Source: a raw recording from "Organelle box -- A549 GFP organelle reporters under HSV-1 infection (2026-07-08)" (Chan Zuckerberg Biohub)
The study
Live A549 human lung adenocarcinoma cells, each well carrying one GFP-tagged organelle marker, were left uninfected or infected with mCherry-tagged herpes simplex virus 1 at MOI 3 and imaged on a spinning-disk confocal every 3 h.

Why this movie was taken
It is one of 18 uninfected fields (wells A2, D2) filmed with this marker for comparison with 32 infected fields; it was not chosen for what it shows. Four panels of one field: top left, GFP-TOMM20 (mitochondrial outer membrane), maximum projection that may not span the whole cell depth; top right, label-free phase, one plane; bottom left, the virus's mCherry channel, one plane, though no virus was added here; bottom right, Hoechst (DNA), one plane. Seven frames at 0, 3, 6, 9, 12, 15 and 18 h, timed from virus addition to the infected wells; 0.351 µm per pixel. Fluorescence has gamma 0.7 and fixed contrast, and the brightest parts can saturate. Bleaching, drift and focus are uncorrected. Cells can move, divide or detach unseen between frames.

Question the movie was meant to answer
Without virus, what do the mitochondrial marker, cell shape, nuclei and cell number do over 18 h, and does anything appear in the mCherry channel?

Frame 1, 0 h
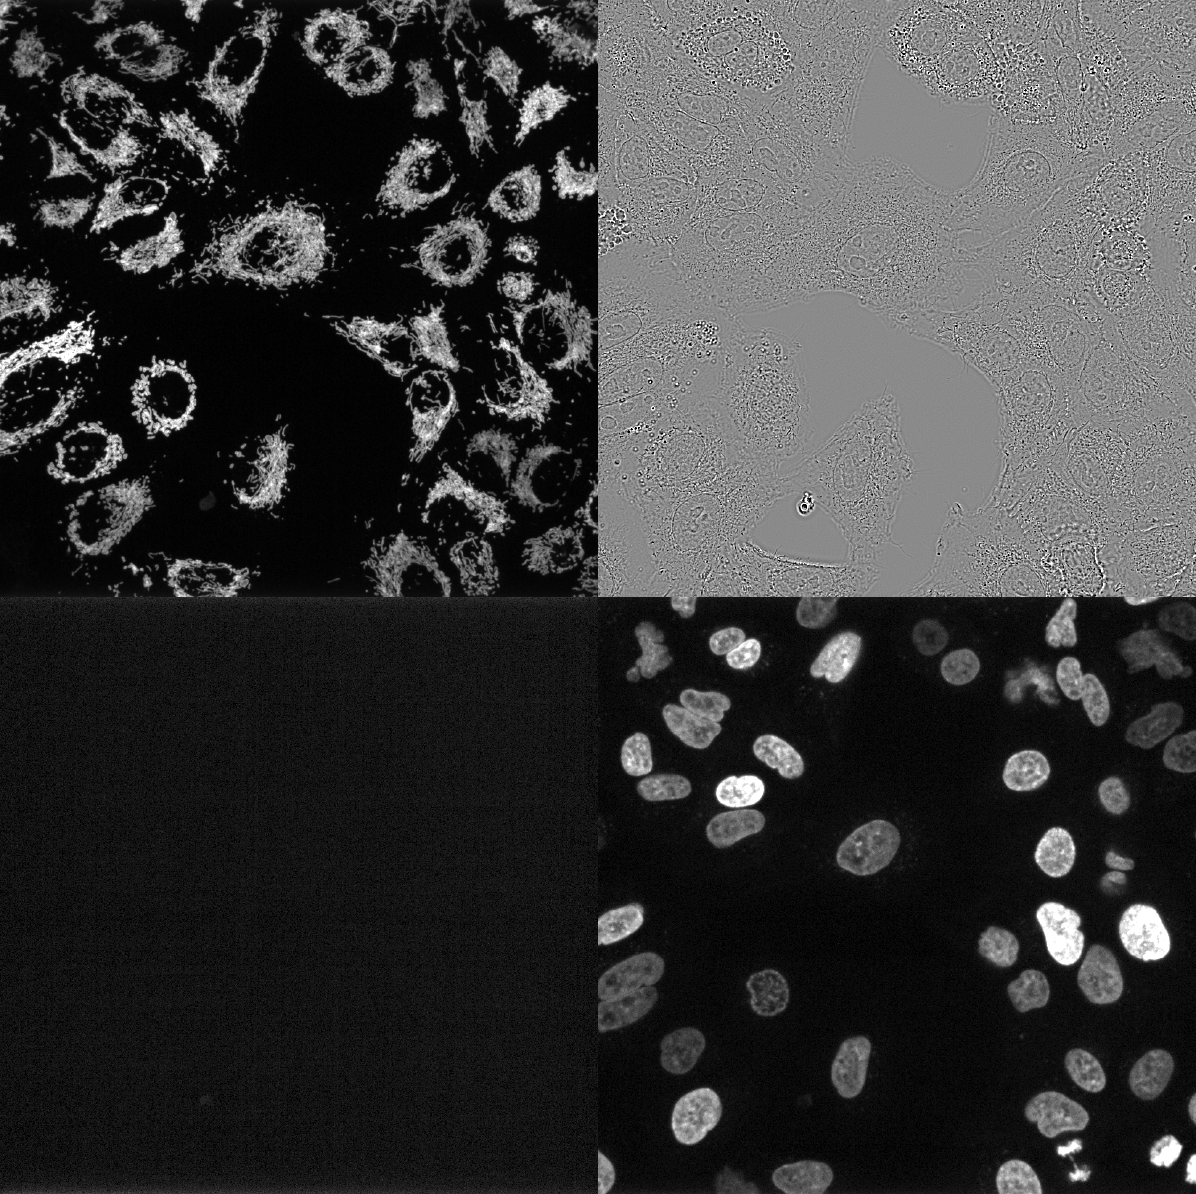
A549 cells are lung carcinoma cells that spread as a flat epithelial sheet, crawl and divide. Their mitochondria supply ATP and are continually remodelled by fusion, fission and transport along microtubules. GFP-TOMM20, a subunit of the outer-membrane import complex, outlines that network, and Hoechst marks DNA. With no virus added, the movie asks how much mitochondria, cell shape and cell number change through ordinary growth, the baseline for judging infection.

At 0 h the culture is healthy, proliferating and not yet confluent: thin, spread cells border open gaps, about 13% of the field in phase, into which they could migrate or grow. Most interphase cells hold dense threads and short rods around the nucleus, thinning toward the periphery. Marker brightness differs between cells, probably through unequal expression or cell thickness.

Several cells are dividing. On the right, two small, closely paired nuclei, each with its own compact mitochondrial cluster, fit daughters finishing division. Near the lower edge, two separated chromatin masses joined by a thin strand suggest anaphase with a chromatin bridge or lagging chromosome, and a compact bright mass beside them is probably another mitosis. A cell beside the large gap has clumped, rim-lined chromatin and short, rounded mitochondria, probably prophase, when mitochondria are known to fragment. Its lower-left neighbour also has short, beaded mitochondria around an interphase nucleus, so stress or low fusion remains possible.

The mCherry channel shows only background, apart from a faint spot at debris that also glows in the other fluorescence channels, so it is likely autofluorescence.

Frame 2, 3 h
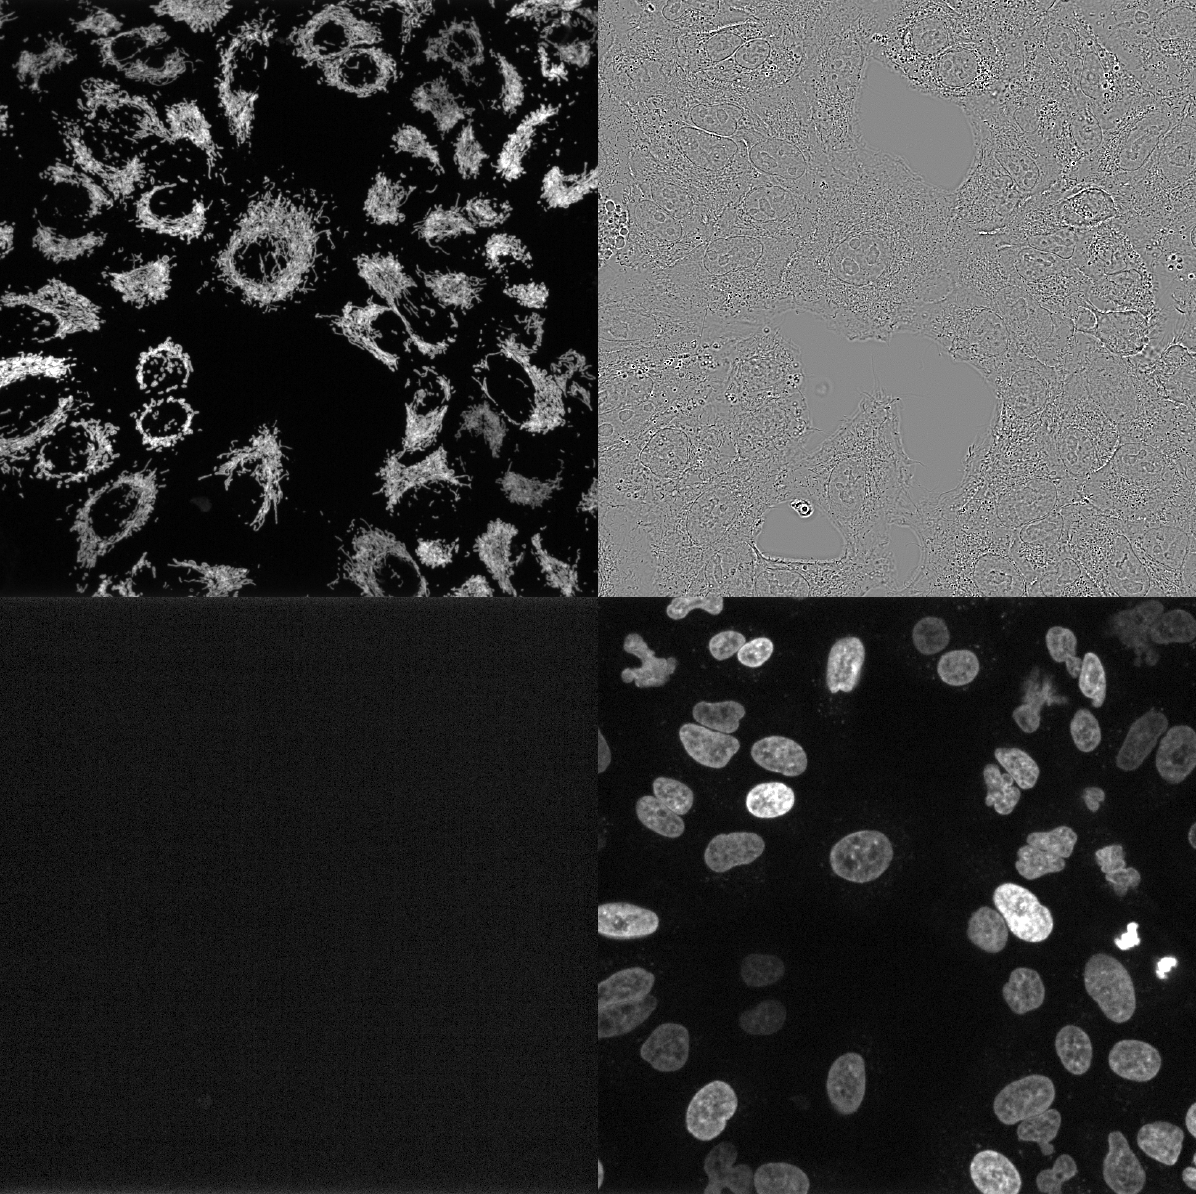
The culture keeps proliferating. The cell beside the large gap that was probably in prophase has become two neighbours with similar, dimmer nuclei, supporting mitosis over stress. Both daughters still hold short, rounded mitochondria ringing the nucleus, so the long threads seen in other cells have not yet re-formed.

On the right, pairs of lobed nuclei now lie where single bright nuclei were, probably newly divided cells, although 3 h steps prevent certain tracking. The small paired nuclei there have probably enlarged as chromatin decondensed. Two compact, very bright chromatin masses near a formerly bright nucleus fit late anaphase or telophase; apoptotic condensation is less likely but not excluded.

Cells have advanced into the large gap, especially from the left, probably by lamellipodial crawling and spreading of the new daughters. Elsewhere, mitochondria remain threadlike and are rearranged as cells change shape. The mCherry channel remains at background apart from the same debris spot.

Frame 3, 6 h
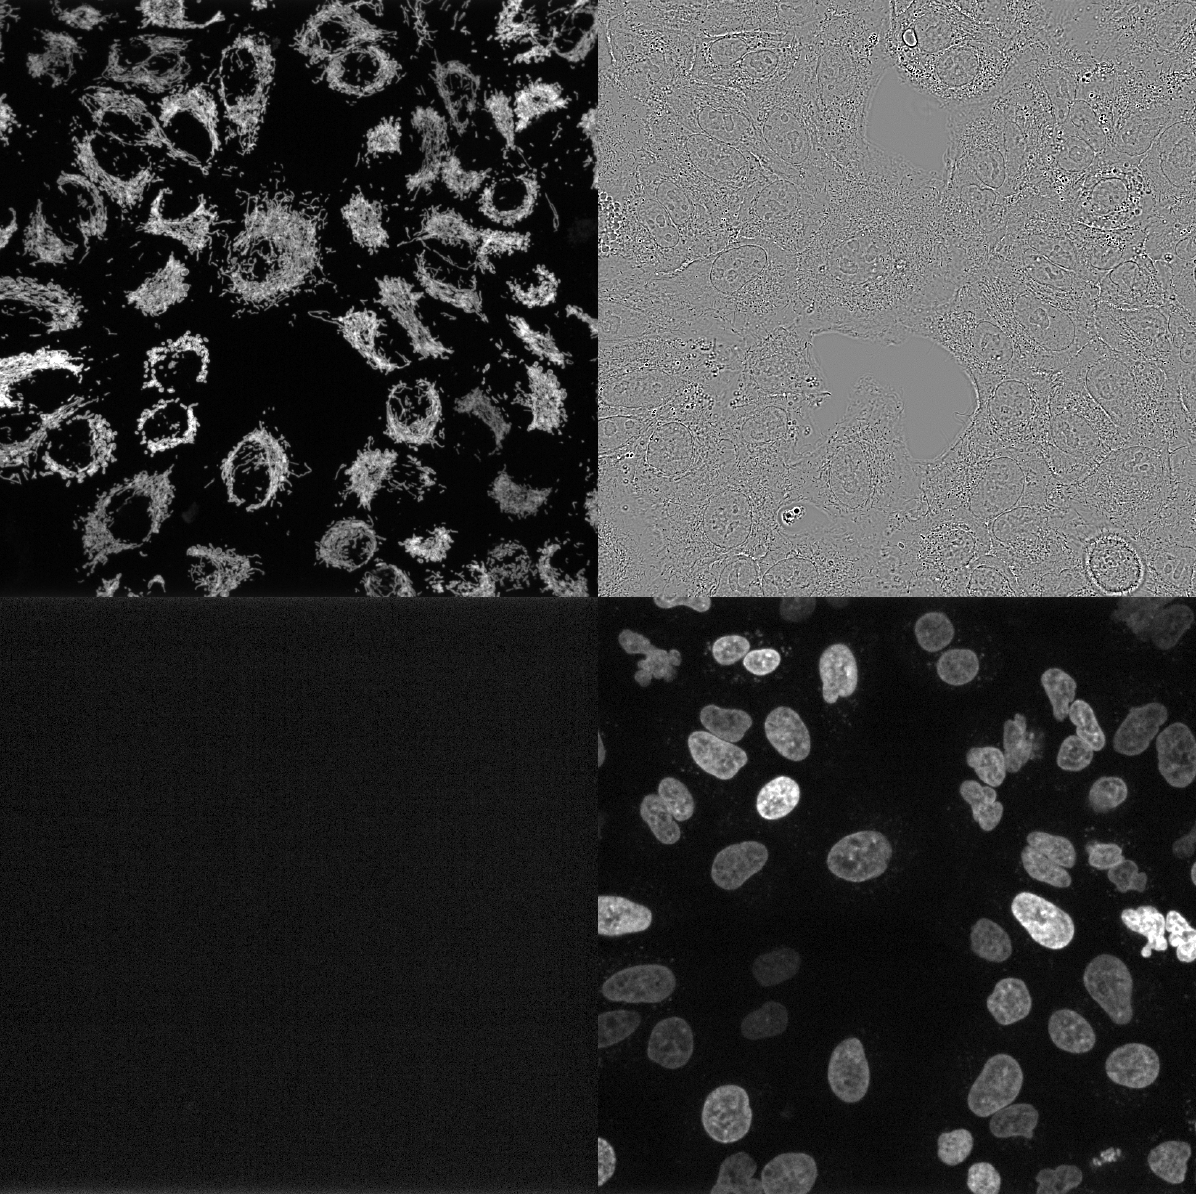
The field keeps dividing. The two compact chromatin masses at the right have opened into paired, bright, lobed nuclei, which confirms telophase rather than apoptosis. Near the lower edge, one bright nucleus has probably given rise to two smaller nuclei, each with its own mitochondrial network. Close by, another cell has rounded up, with clumped chromatin and dispersed short mitochondria, fitting prometaphase or metaphase.

The two daughters beside the large gap still lack mitochondrial threads. TOMM20 outlines rounder beads, more of them with hollow centres, but they are no wider than at 3 h, so swelling is not shown. The interphase cell just left of them has had similar beads since 0 h. Mitochondria normally re-fuse into a connected network as cytokinesis ends (PMC8595210), so division alone now explains this state less well; impaired fusion or stress is possible. A few cells on the right also have rounded mitochondria, so the infection baseline is not uniformly threadlike.

Spreading cells have narrowed the large gaps and nearly closed the small lower ones, leaving about 5% of the field bare. No virus-like mCherry signal appears; only the debris spot remains, barely above background.

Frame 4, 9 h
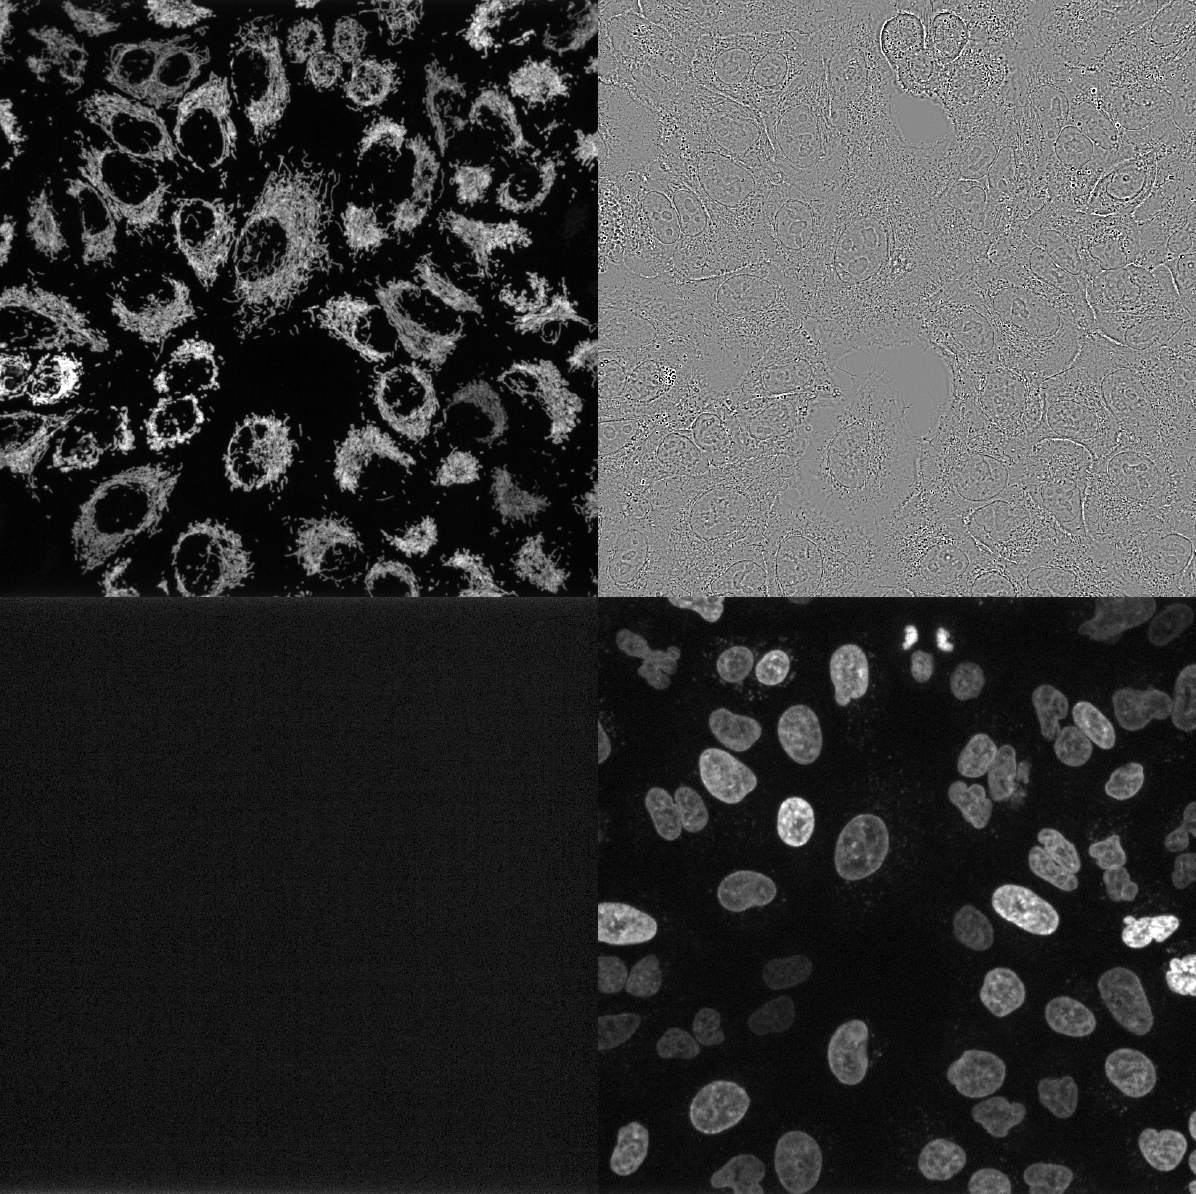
Proliferation continues, with several cells completing mitosis. At the upper gap, two neighbours have become a cluster of four small cells: two rounded ones with condensed, separated chromatin, fitting late anaphase or telophase, and two with small, re-formed nuclei. Both neighbours probably divided, slightly out of step. At the left, two large nuclei have each probably given way to a smaller pair. One of those parents had carried short, rounded mitochondria since 0 h, too long before division for pre-mitotic fission to explain them, and its daughters still hold short, clumped ones. The cell that was rounded up near the lower edge has left mitosis, and a small new nucleus nearby may be one of its daughters.

The daughters beside the large gap are unchanged: TOMM20 still outlines beads and short rods of similar width, some hollow, and threads have not returned. Their beaded neighbour has now passed the same state to its own daughters, so low fusion or stress affects a local group of cells. The cell below them now has shorter mitochondria too.

Many lobed nuclei have kept their shape, so lobing alone was weak evidence of recent division. Advancing cell margins further narrow both gaps, which now cover only about 2% of the field. mCherry stays at background.

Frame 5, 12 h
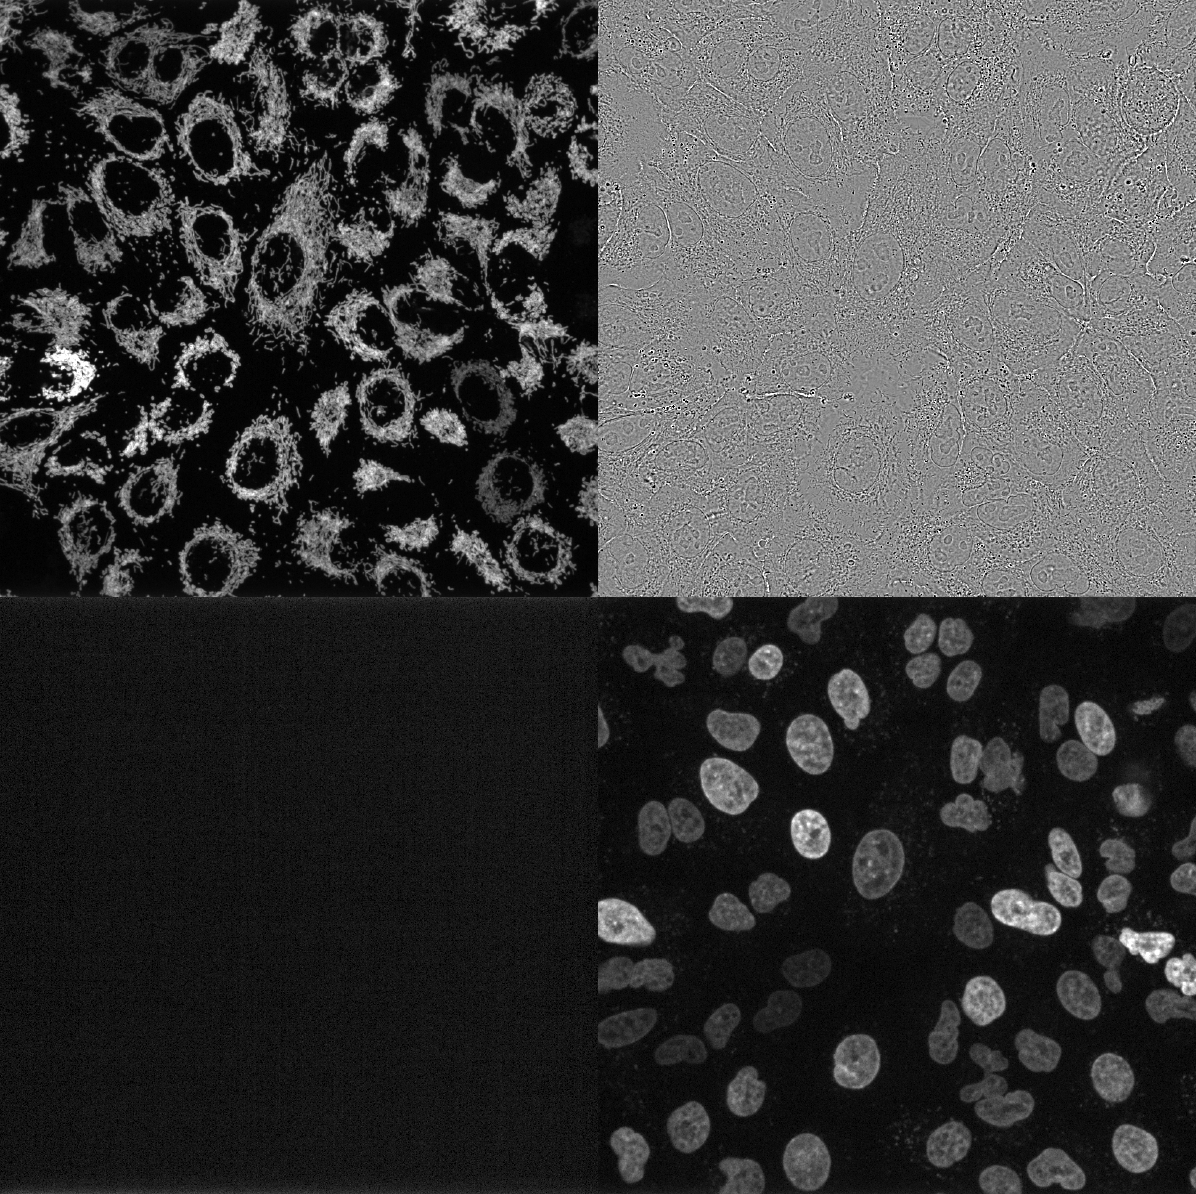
The sheet is still proliferating and has become essentially continuous. In the upper cluster, the two condensed chromatin masses have opened into small nuclei, giving four interphase cells and confirming telophase. Two larger nuclei, one above the former large gap and one near the lower left, have each probably given way to a smaller pair with separate mitochondrial networks. Two more have probably divided on the right: a large nucleus right of lower centre is replaced by an elongated and a deeply lobed nucleus, each with about half its Hoechst signal, and another near the right edge by two dim, lobed ones. At the upper right, a rounded cell holds a bar of chromatin amid dispersed mitochondria, fitting metaphase. Just below it, a bright, hazy nucleus could belong to a rounding or dying cell.

The new lower-left daughters already carry short threads, whereas the older pair beside the former large gap still has beads and short rods. That contrast strengthens the case for persistently low fusion or stress in this pair, rather than a normal delay after mitosis.

Spreading cells have covered the large gap with thin margins and left at most a sliver of the upper one, probably aided by crowding from new daughters. mCherry remains at background.

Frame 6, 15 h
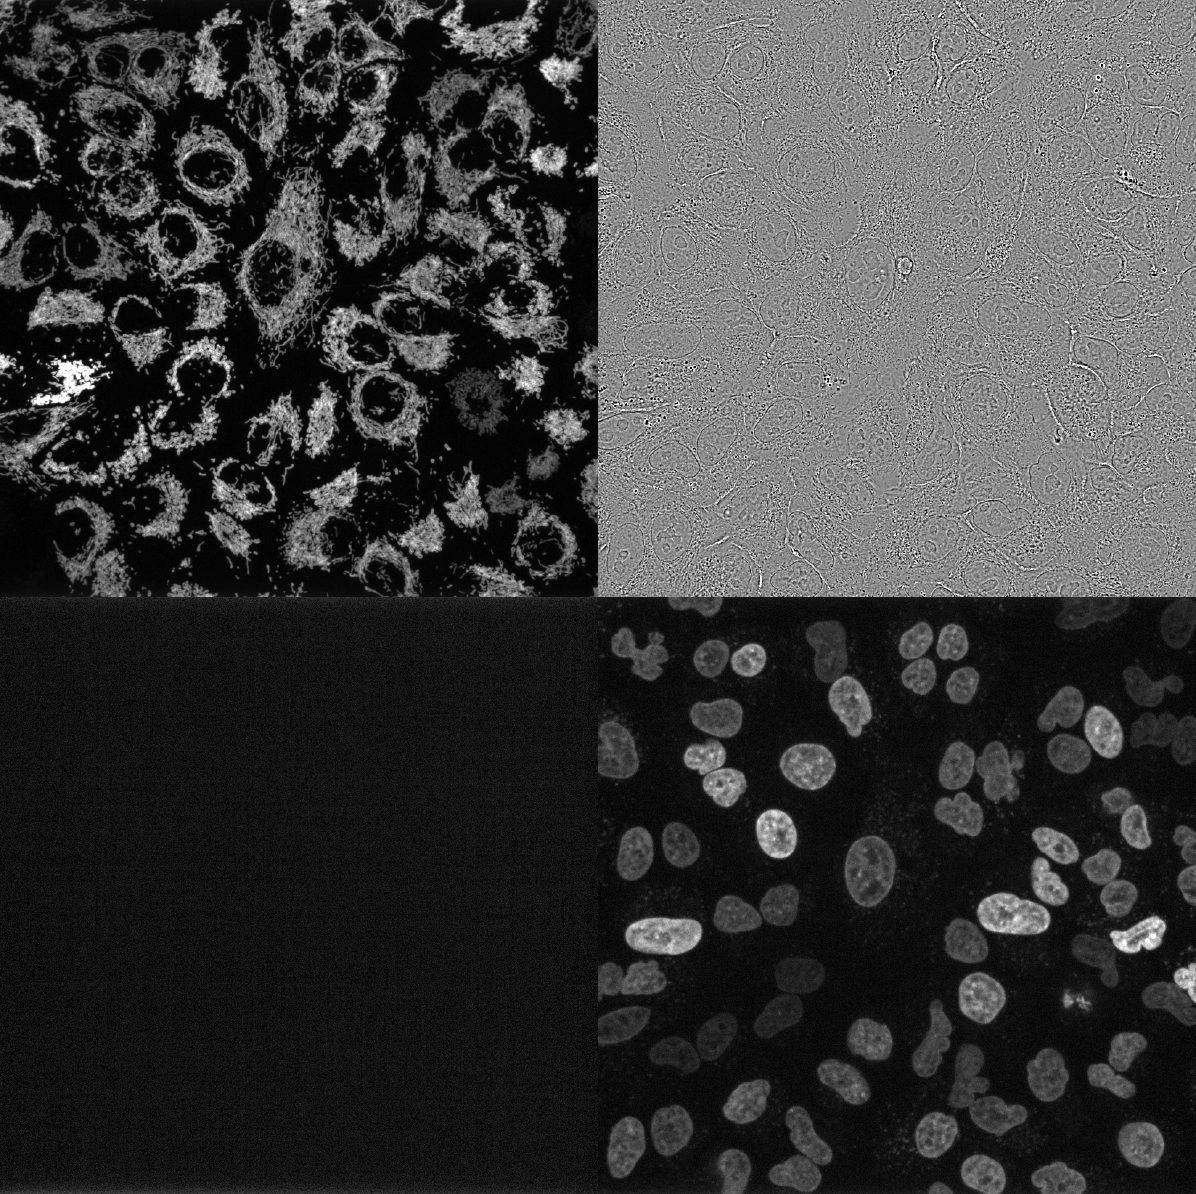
Division continues briskly in a closed sheet, so contact has not yet arrested these carcinoma cells. The upper-right metaphase has probably resolved into two lobed nuclei, with compact mitochondrial clusters on their outer sides. The hazy nucleus below it has been replaced by two small nuclei, which favours division over death. Large nuclei at the upper left, lower centre and lower edge have each probably given way to a smaller pair; the lower-centre pair shares the parent's Hoechst signal equally.

One of the two cells with weak TOMM20 has divided, and both daughters are similarly dim. The other is now in mitosis, with condensed chromatin inside scattered short mitochondria. Low expression therefore seems to be inherited, and the two may be sisters.

Short threads already surround the new lower-centre nuclei, whereas the older pair beside the former gap still holds rounded beads, some hollow. One of the lower-left daughters that carried short threads at 12 h has now shifted toward short, granular mitochondria. It was born only hours ago, so approaching mitosis is unlikely and stress or a local shift toward fission is likelier. mCherry stays at background.

